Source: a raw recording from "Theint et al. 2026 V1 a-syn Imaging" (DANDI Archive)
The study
Lewy body dementias involve alpha-synuclein aggregates in cortical neurons and impaired visual perception. The authors inject primary visual cortex (V1) of Thy1-jRGECO1a mice with alpha-synuclein pre-formed fibrils, which seed aggregates, or a control solution, and image the awake mice through a cranial window over the following months.

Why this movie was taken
It is one of many recordings made to compare neuronal activity between groups and over time. Awake, head-fixed mouse, black screen, no visual stimulus, 4 months after injection; the file does not say which injection. Two-photon imaging of upper-layer V1. The red calcium indicator jRGECO1a brightens in neurons and their processes when they fire; it does not report aggregates. Left: fluorescence. Right: same field, rise above each pixel's 30th percentile in the clip, smoothed, black 0% to white +61%; faint flickering grain is photon noise. Raw rate 10 Hz, 4 raw frames averaged, so 0.4 s per frame; 150 frames, 0 to 59.6 s, excerpted from a 3000-frame recording. Pixels 1.1 µm. Frames were rigidly aligned (largest shift 11 raw pixels); motion in depth remains and can mimic brightness changes. Bleaching is uncorrected. Orientation may be rotated or mirrored. The clip was not chosen for its content.

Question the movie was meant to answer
How much spontaneous activity do V1 neurons show without visual stimulation, which cells are active, and when?

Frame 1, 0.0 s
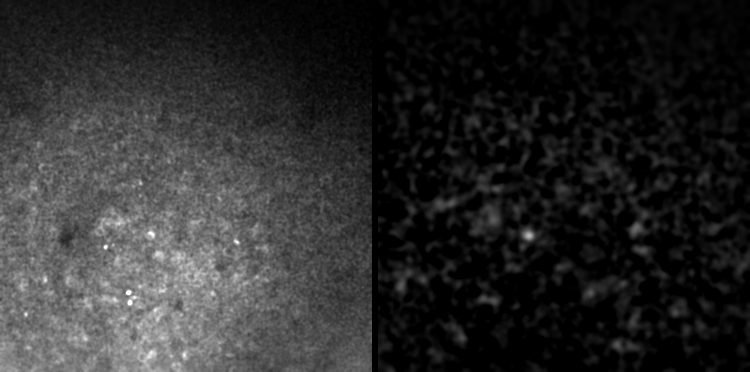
Upper-layer V1 is a dense sheet of excitatory cell bodies embedded in neuropil, the felt of dendrites and axons through which they receive thalamic, local and feedback input. When a neuron fires, voltage-gated channels admit calcium, which binds jRGECO1a and brightens it; the signal then falls as pumps and buffers clear the calcium. In layer 2/3 of V1 in Thy1-jRGECO1a lines, half of it is gone in 110 to 180 ms (anaesthetised mice, PMC6181368), so each 0.4 s frame blurs spikes into bursts and a brief burst may fill only one or two frames. With a black screen, any firing should come mostly from internal sources: recurrent circuits, arousal and movement. The study asks whether seeded alpha-synuclein changes that activity, but this mouse's injection is unknown and aggregates are invisible here.

At this moment the local network is mostly quiet. One compact structure stands clearly above its own baseline, and it coincides with a small bright body in the fluorescence image, so it is probably an active small soma or a dendrite cut across, though a shift in depth could mimic this in a single frame. Fainter patches nearby barely exceed photon noise. The diffuse glow is mainly neuropil, with few resolvable somata; dark gaps are probably vessels or unlabelled cells. The sharp, bright puncta that show no matching rise are probably indicator stored in lysosomes, as reported for jRGECO1a in mouse V1 and in these lines (PMC4846379, PMC6181368).

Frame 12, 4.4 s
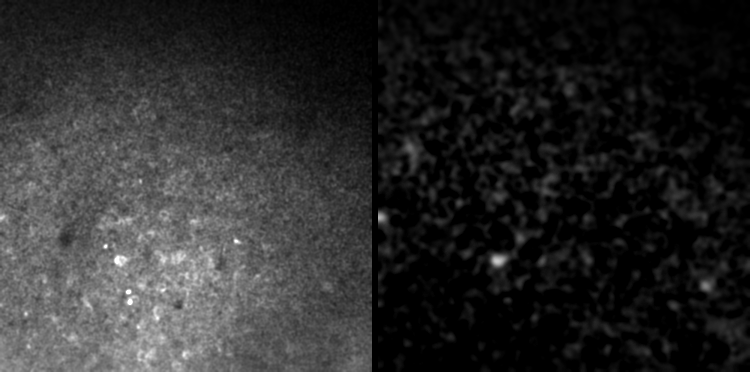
V1 neurons are firing sparsely and in turn, with different cells active at different moments. The structure that stood out at the start stayed up for about a second and was back near baseline by 1.6 s, so it probably fired more than one brief burst. At 1.6 s several compact bodies a few cell widths apart rose together, perhaps through shared input, but none stayed up.

By 4.4 s a new neuron dominates. It was a faint ring at 2.8 and 3.6 s, probably cytoplasmic indicator around a darker nucleus, and then brightened sharply without its neighbours, which favours a real burst over a depth shift. Weaker rises appear far from it.

From 2.0 to 2.8 s, nearly the whole field sank by about a tenth and then recovered, with a shorter dip at 4.0 s. The cells and puncta kept their places and contrast throughout, and the rings merely showed up better as the glow between them dimmed. That favours a lull in the diffuse calcium signal of the neuropil, probably a drop in shared input, over motion in depth.

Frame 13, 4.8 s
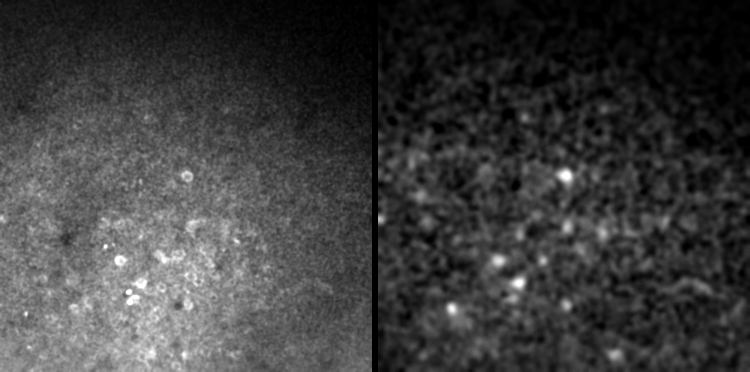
V1 has moved from one neuron firing at a time to a group firing almost together. Within one 0.4 s frame, about nine cell bodies rise clearly above baseline, scattered over many cell widths, while cells between them stay low. The strongest is a well-isolated neuron, now a bright ring of cytoplasmic indicator around its nucleus. The neuron that led at 4.4 s is still up; since this indicator loses most of its signal within 0.4 s of the last spikes, it probably kept firing. The neuropil between the cells also brightens, by about a tenth, as expected if many axons and dendrites are active, and a thin curved process, probably a dendrite, appears off to one side.

Shared recurrent input, or a brief arousal or movement, could recruit such a group. Movement could also shift the focal plane, but here the calcium-independent puncta dim by only about a tenth, hardly more than their usual scatter, and cell outlines stay crisp, so displacement is probably a minor part of this rise. Cells that decay at their own pace over the next second would favour firing.

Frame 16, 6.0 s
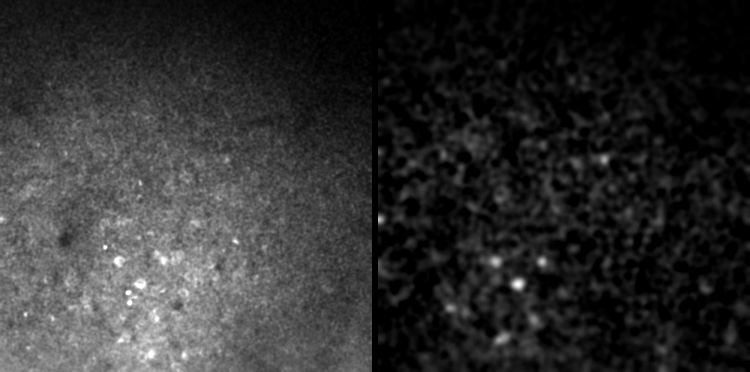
The broad co-activation fades over about a second, leaving a few neurons near one another with raised calcium signals. The isolated neuron stays strong at 5.2 s, then falls to a sixth or less of its peak by 5.6 s, leaving only a faint ring in the same place. That is the pace expected of this fast indicator once spiking stops, so the fall needs no depth motion. The curved process has already vanished at 5.2 s, when several other cells light up for just one frame, as brief bursts would.

Other members of the group decline more slowly, to roughly two thirds of their 4.8 s signal, and so probably keep firing at a lower rate. The brightest of the remaining neighbours dims at 5.2 s, then rebounds at 5.6 s and holds at 6.0 s while the surrounding neuropil falls back, which looks like a second burst. Puncta are steady throughout. The 4.8 s group is therefore mostly a real co-activation whose members ended at different times, probably after a brief shared drive.

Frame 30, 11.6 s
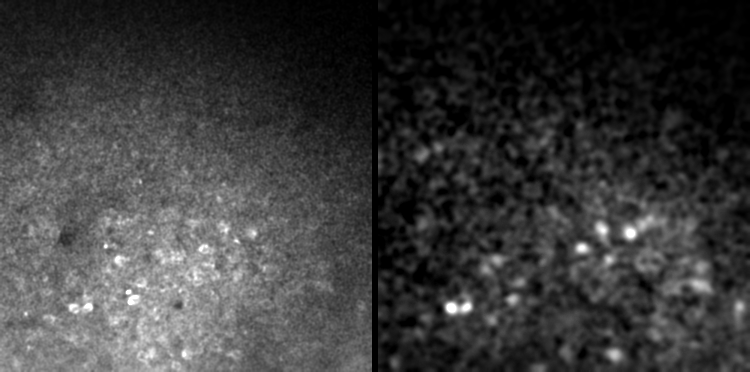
V1 spends most of this interval in sparse, alternating activity, falls into a lull, then several neurons rise together as the local neuropil brightens. The neuron that led at 6.0 s falls in two steps to near baseline by 6.8 s, as calcium clearance would give. Other cells take over in turn: one peaks at 7.2 s, another is strong from 7.6 to 8.4 s, and a third, far to one side, peaks at 9.2 s. One compact body stays modestly raised until 10.0 s, through repeated firing or a slow focal drift.

At 10.4 to 10.8 s nearly the whole field falls, to about 13% below its usual level. The cells and puncta keep their contrast while the glow between them dims, so the neuropil signal itself has probably dropped, in a brief lull of shared input.

By 11.6 s the cell of 8.0 s fires again with a touching partner, a separate group of three is bright, and about ten bodies are raised in all. The neuropil brightens unevenly, by about 18% beyond the group of three but only a few percent on the opposite side. This uneven pattern, with puncta almost unchanged, fits recruitment through shared local input, perhaps with movement or arousal, better than brain motion.

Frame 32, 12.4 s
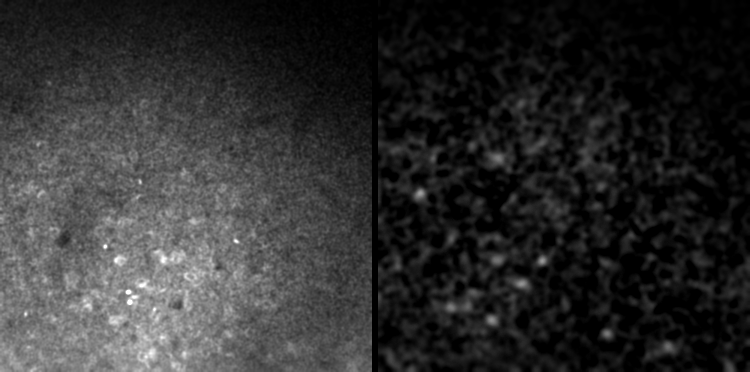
The group's raised signals collapse within 0.8 s, leaving V1 with only weak, scattered rises. The touching pair falls in steps, much dimmer at 12.0 s and faint by 12.4 s, as expected if calcium is cleared after a burst. The separate group of three and its surrounding neuropil drop mostly within one frame; the strongest of the three is down to about 40% at 12.0 s and 20% at 12.4 s. Such a fall is well within the speed of jRGECO1a in these mice, so a burst that simply ended is enough to explain it.

Several other cells rise just as the group fades. One beside the puncta is strongest at 12.0 s and about half that at 12.4 s, so activity probably passes to other neurons for a moment rather than the focal plane moving, and the puncta are steady over these frames. The 11.6 s group is a good candidate for a brief local co-activation. By 12.4 s the neuropil is back near its usual level rather than below it, so the network has returned to its resting state and has not fallen silent.

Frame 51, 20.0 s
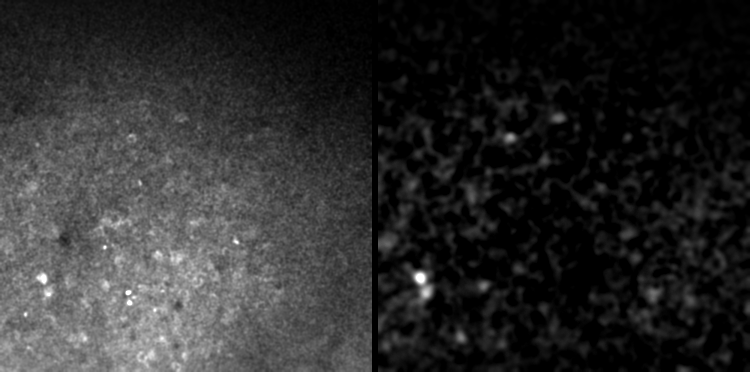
V1 shifts from a brief shared rise back to sparse firing, ending with one strong local burst. At 13.6 s the neuropil brightens by about a tenth over much of the field, and two well-separated cell bodies stand far above it. They decline over the next two frames and by 14.8 s have faded, when nearly the whole field is at or slightly below baseline. Calcium clearance accounts for the cells, and a lull in shared input probably for the field, since puncta and cell outlines do not change. Such swings may accompany changes in arousal or movement, which we cannot see here.

Single cells then rise in different places. The clearest is strong at 15.2 and 15.6 s, weaker at 16.0 s and strong again at 16.4 s, with a distant cell up over much of the same time; another peaks alone at 16.0 s, and two more are raised around 18.4 s. This is repeated firing in individual neurons with little change in the neuropil.

At 20.0 s two adjacent bodies, inconspicuous at 18.8 s, become some of the brightest structures present while the surrounding neuropil stays low. This favours real firing, perhaps from common input, although one could be a process of the other. Their decay will help decide.

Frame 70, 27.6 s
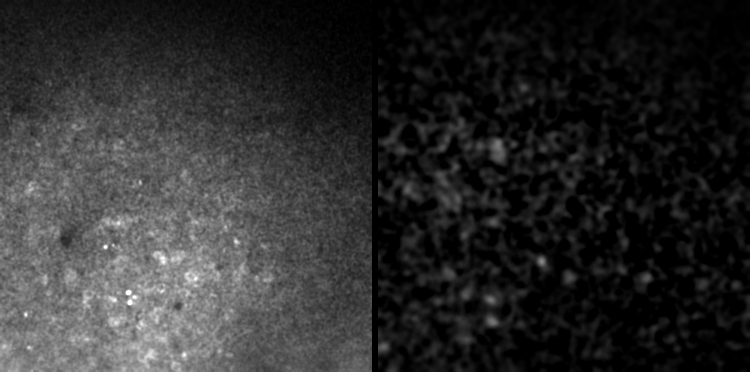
V1 goes through another shared rise and fall, then returns to sparse firing carried by a few strong cells. The adjacent pair from 20.0 s fades in steps through 20.4 and 20.8 s and is near baseline by 21.2 s. A stepwise fall over about a second, in an otherwise steady field, favours real firing that tapered off.

At 22.0 s a neuron at the margin of the field flashes strongly for one frame. At 22.4 s the neuropil brightens by about 9% and an isolated neuron, visible as a small ring, stands well above it; a second body rises within the brighter neuropil. From 24.0 to 24.8 s almost everything lies below baseline, by up to 14%, although cell rings and puncta are unchanged. That fits a lull in shared input rather than depth motion.

One compact body is then weakly raised from 25.2 s to 27.6 s, through repeated small bursts or slow focal drift. Stronger bursts come from other cells: one peaks at 26.8 s together with the marginal neuron, firing for the second time, and another becomes the brightest structure at 27.2 s, when the first is still up. All have dropped by more than half at 27.6 s, as calcium clearance would give.

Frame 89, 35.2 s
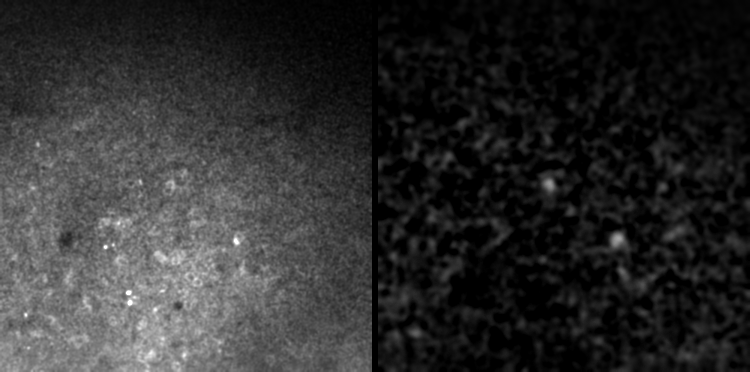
V1 passes through a third broad rise, with a few cells active on their own schedules around it. At 28.8 s the neuropil brightens by about 8% and one neuron becomes a very bright ring, joined by several weaker bodies. It falls to about 40% at 29.2 s and is gone by 30.0 s, a clear calcium decay. The neuropil then settles slowly to only about 3% below its usual level at 30.8 to 31.2 s, much shallower than the earlier lulls. The rise suggests fluctuating shared input, perhaps tied to arousal.

One compact body, already raised at 27.6 s, stays up until 34.8 s, weakest at 31.6 s, and is low by 35.2 s. This outlasts a single burst, so repeated firing is likely unless it drifted slowly in focus. Another cell is modestly raised until 30.4 s, undetectable at 31.2 s, then strong at 32.8 and 33.2 s while its neighbours stay low, and dims by steps through 34.0 s, a separate burst of firing.

At 35.2 s two bodies are newly raised. One is a faint ring beside a familiar bright punctum, so the punctum may be a lysosome-like deposit within or against that neuron, and the ring, not the punctum, would then report its firing.

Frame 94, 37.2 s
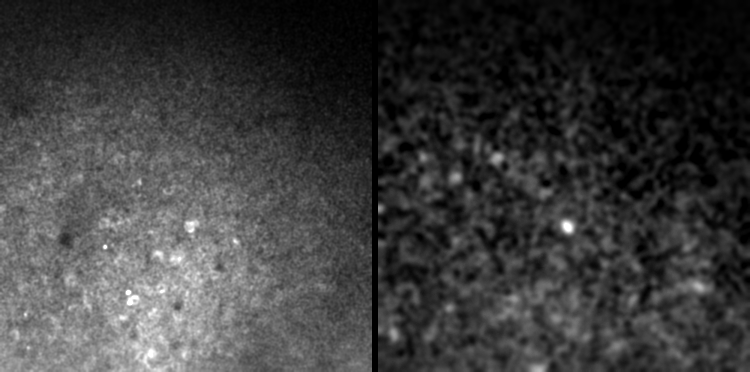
V1 moves from a quiet spell into another neuropil rise, and one neuron is now strongly raised. Of the two bodies at 35.2 s, one falls to about a third by the next frame, which this fast indicator allows after a brief burst. The ring beside the familiar punctum fades in steps over more than a second, while the punctum itself stays in place, so that cell probably kept firing for a while.

The neuropil brightens by 9% at 36.4 s, sinks most of the way back at 36.8 s and rises again to 12% at 37.2 s. Puncta and cell outlines hold steady, so these are probably two brief surges of shared input. Three bodies stand out at 36.8 s, between the surges, one strongly, and all are much weaker one frame later, so cells and neuropil do not simply rise together.

The neuron at 37.2 s is barely visible at 36.8 s, then appears as a bright ring-like body, and a fainter ring beside a known pair of puncta may be another cell recruited with it. How they decay will be the better test.

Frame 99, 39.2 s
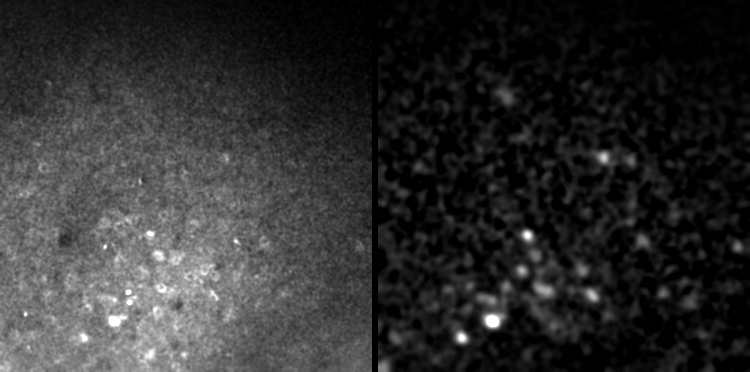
V1 now has its clearest run of staggered firing: about six neurons in one neighbourhood rise and fall on separate schedules while the neuropil drops back. This weakens my 37.2 s suggestion of a growing shared input and favours local or cell-specific drive.

The neuron at 37.2 s holds through 37.6 s, then halves at 38.0 s and fades by steps to baseline by 39.2 s, a good calcium decay. Three others are bright at 37.6 s: one stays high through 38.8 s and dims at 39.2 s, one remains raised to the end with a dip at 38.0 s, and one falls by half, then fires again at 38.8 s. A fifth, modestly raised from 37.2 s, jumps at 38.4 s and stays very bright through 39.2 s, probably through repeated firing. A sixth joins only at 38.8 s and is strongest at 39.2 s.

The weaker bodies at 39.2 s are less certain, but the puncta do not change as they appear, so a few more cells are probably joining.

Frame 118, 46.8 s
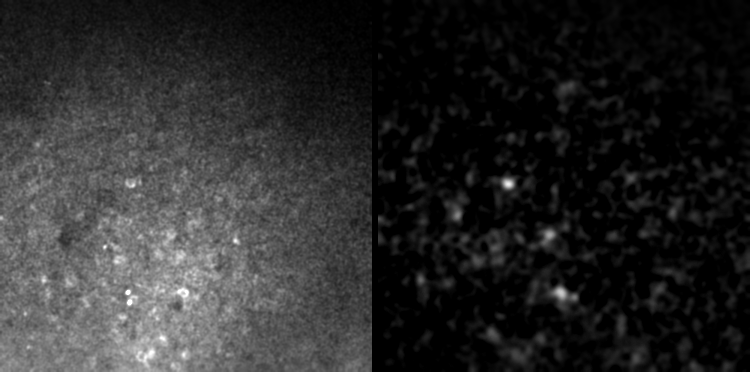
V1 drops from the staggered burst into a lull, is jolted during a new rise, and returns to sparse firing carried by different cells. The cells of 39.2 s do leave remnants at 39.6 s: the brightest steps down by about half at a time, to baseline by 40.4 s, as calcium clearance predicts. The neuropil falls with them to about 8% below its usual level and stays there to 40.8 s, a lull in shared input.

At 42.0 s the neuropil brightens by 9% and several neurons light up at once, three of them still strong at 42.4 s. But the tissue has moved: fine structure smears, small puncta lose about half their contrast, and they stay blurred until 43.6 s. The mouse probably moved, which could drive the network and also carry these cells into the plane. When the image sharpens at 44.0 s, cells not seen before remain, so the tissue has probably settled at a slightly different depth.

Two of those neurons then follow their own courses. One, strong at 42.4 s, peaks again at 44.4 s and declines. The other, a clear ring that also began at 42.0 s, fades, then climbs to a second peak at 45.6 s and is still up at 46.8 s. Their offset second peaks, in a sharp image, favour separate firing. Others nearby peak at 45.2 and 46.4 s, and at 46.8 s one more ring has just risen.

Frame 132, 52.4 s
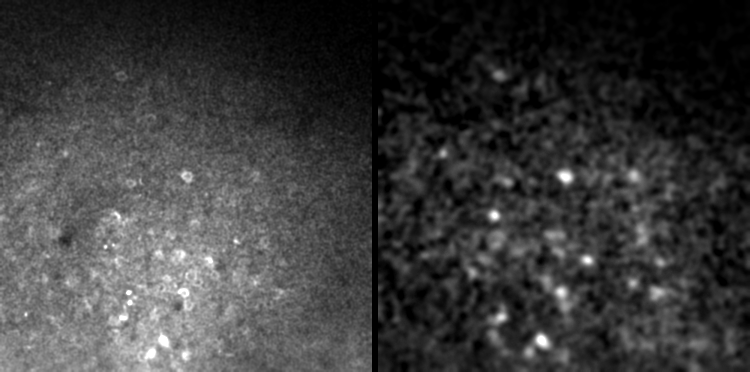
V1 has a small set of neurons firing repeatedly on separate schedules, then a widespread co-activation at 52.4 s. Most of this set became visible only after the 42 s jolt, so it probably belongs to the slightly different depth now in view. The ring that rose at 46.8 s peaks at 47.2 s, again at 49.6 s and again at 50.8 s, with weak frames between, and is up once more at 52.4 s: repeated bursts. Another cell is strong at 48.4 and 50.0 s. A third, raised in nearly every frame since 46.4 s, peaks from 50.4 to 51.2 s and then declines. The upper ring stays up to 48.8 s, then weakens. A new neuron outside this cluster joins at 50.4 s, is strongest at 51.2 s, and dims by 52.0 s.

At 47.6 s nearly the whole field dips while these cells remain raised, so a fall in neuropil need not mean they stop firing. At 50.4 s the neuropil rises by about 6% with several of them.

By 52.4 s about eleven scattered bodies and the neuropil, up by 11%, rise together, including the isolated neuron that led the 4.8 s group, inconspicuous at 51.6 s. Shared input, perhaps arousal, could recruit them. Puncta are only slightly dimmer, so displacement probably adds little.

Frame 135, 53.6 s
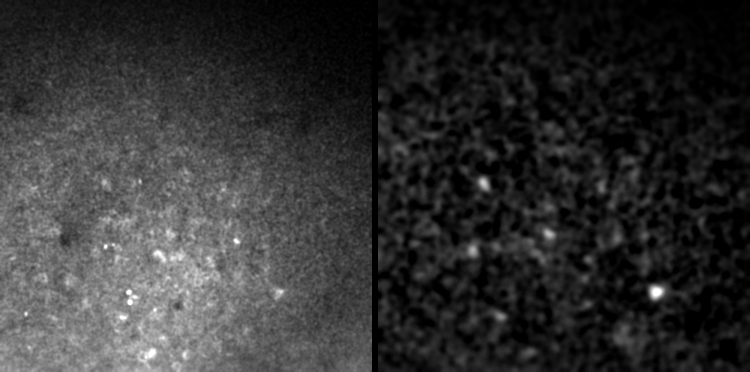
V1's broad co-activation fades within about a second, leaving one neuron dominant. That neuron, which had fired strongly around 51 s, is moderately raised at 52.4 s, climbs at 52.8 s and is very bright at 53.2 and 53.6 s while the surrounding neuropil sinks. Its build-up against a falling background favours repeated firing; its angular body would suit a pyramidal soma.

The other cells decay rather than vanish. The isolated neuron stays strong at 52.8 s, halves at 53.2 s and is near baseline at 53.6 s. An oval body, a strongly raised ring and another bright ring each lose about half their signal per frame, and a central cell persists to 53.2 s before fading. Halving every 0.4 s is slower than the indicator itself, so these neurons probably tapered off with a few late spikes. Their graded falls, with puncta returning to their usual brightness, make the 52.4 s group mainly a real co-activation, as at 4.8 s. A thin process appears only at 52.8 s.

A separate body rises sharply at 53.2 s and is dimmer at 53.6 s, probably a brief burst, and a second one near it follows the same course.

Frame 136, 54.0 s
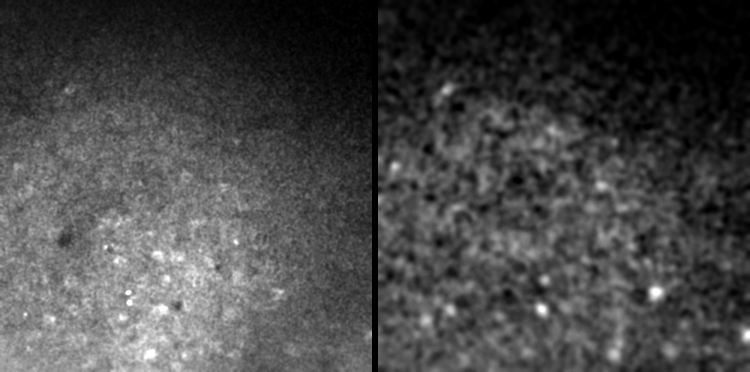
V1 neuropil brightens across most of the field, by about 17%, the broadest surge so far, and the tissue begins to move with it. The four lesser bodies raised at 53.6 s no longer stand out, but most of their own signal remains; they are mainly submerged in the brighter surround. Meanwhile others appear far apart: a strong compact one, weaker ones near it, and one in a distant region where little had been visible. Small puncta have dimmed by about a fifth, as expected if the focal plane has started to move, so some of these new bodies may have been carried into view.

The dominant neuron is still strongly raised for a third frame, consistent with sustained or repeated firing. Yet its angular body now looks thinner and dimmer, probably a different slice through the cell, so its amplitude is unreliable.

A movement of the mouse could explain both parts, displacing the brain and driving shared input to V1. Displacement alone is a poor account of a gain this even across the field, because cell outlines have not yet smeared. New bodies that outlast the shift and fade separately would be better candidates for firing.

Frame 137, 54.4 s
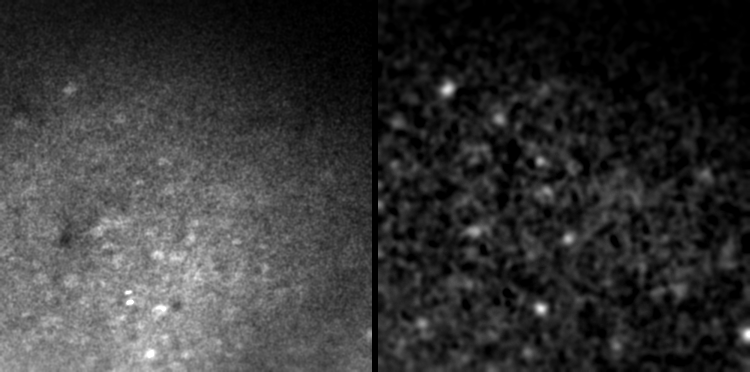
V1 tissue is clearly displaced in this frame, while its neuropil falls back from the broad rise and the set of raised cells turns over again. The paired puncta are drawn out along one direction, as if the tissue shifted while the frame was being averaged, and isolated puncta have lost about half their contrast. This is the strongest movement since 42 s. The neuropil still lies about 6% above its usual level; a fall this fast is possible for the indicator, so shared input may have ended as the movement peaked.

The dominant neuron, very bright at 54.0 s, has lost its angular outline and is down to about a third or less. Calcium clearance alone could do that in 0.4 s, but since the focal plane has moved too, the cell may simply have left it.

Two cells do carry over from 54.0 s. The compact body stays strong, and the isolated one in the distant region brightens further while the neuropil sinks, which favours firing. Because the tissue still seems to be moving, though, they have not yet outlasted the displacement. Several weaker new bodies between them are less certain.

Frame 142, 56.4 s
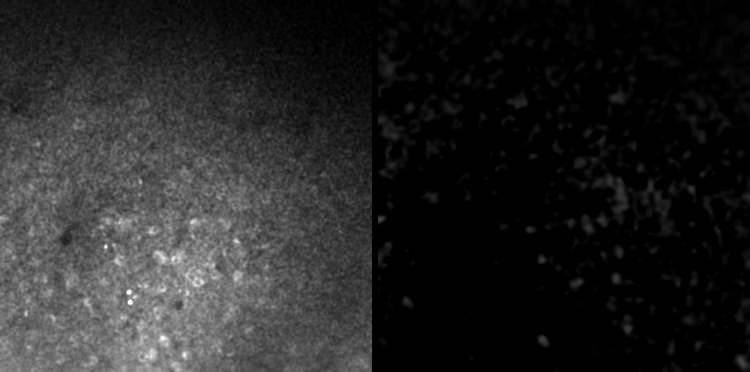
V1 passes from rapidly changing signals during the movement into another field-wide low, with no cell strongly raised at 56.4 s. The two candidates from 54.4 s both outlast it for a frame: the isolated distant neuron dims at 54.8 s and is gone by 55.2 s, and the compact body holds through 54.8 s and falls to under a third at 55.2 s. Both courses fit calcium clearance, though the puncta are still recovering from the jolt and do not look fully normal until 56.0 s.

A central neuron becomes a very bright ring at 54.8 s, and one of an adjacent pair elsewhere peaks at 55.2 s and keeps about half its signal a frame later. Brief bursts would do this, and displacement may add to the turnover. At 56.0 s, with the image sharp again, five or more bodies are raised, including one also up at 55.6 s and the compact central body that was raised for much of the first 37 s; these are better firing candidates.

By 56.4 s the neuropil sinks about 9% below its usual level within one frame and those cells fall with it. Cell outlines and puncta stay nearly unchanged, showing only more clearly as the glow dims. That favours a lull in network activity, in cells and neuropil together, over another focal shift.

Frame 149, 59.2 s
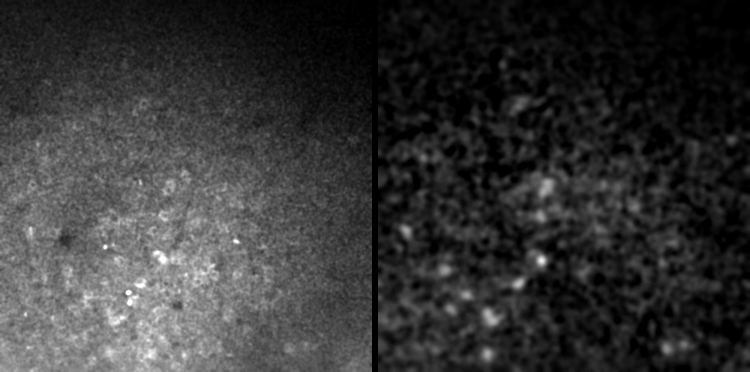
V1 climbs out of its low, with one neuron rising first and a local group and the neuropil following. The field is lowest at 56.8 s, about 12% below its usual level, and stays below it to 57.6 s. Fine structure and puncta hold steady meanwhile, so a lull in shared input is the likelier cause.

A compact central body, also raised at 56.0 s, returns at 57.2 s while its surroundings are still dark, and it is raised in every frame to 59.2 s, dipping slightly at 58.4 s. This outlasts one brief burst, so it probably fires repeatedly, although the same body was absent for long stretches when the tissue sat at a slightly different depth. Two other neurons build from 58.0 s, peak together at 58.8 s and fade unequally by 59.2 s, which fits near-synchronous bursts.

At 59.2 s the neuropil brightens broadly, by about 6%, and weaker bodies join, most plausibly through returning shared input, since the puncta show no sign of displacement in this frame.

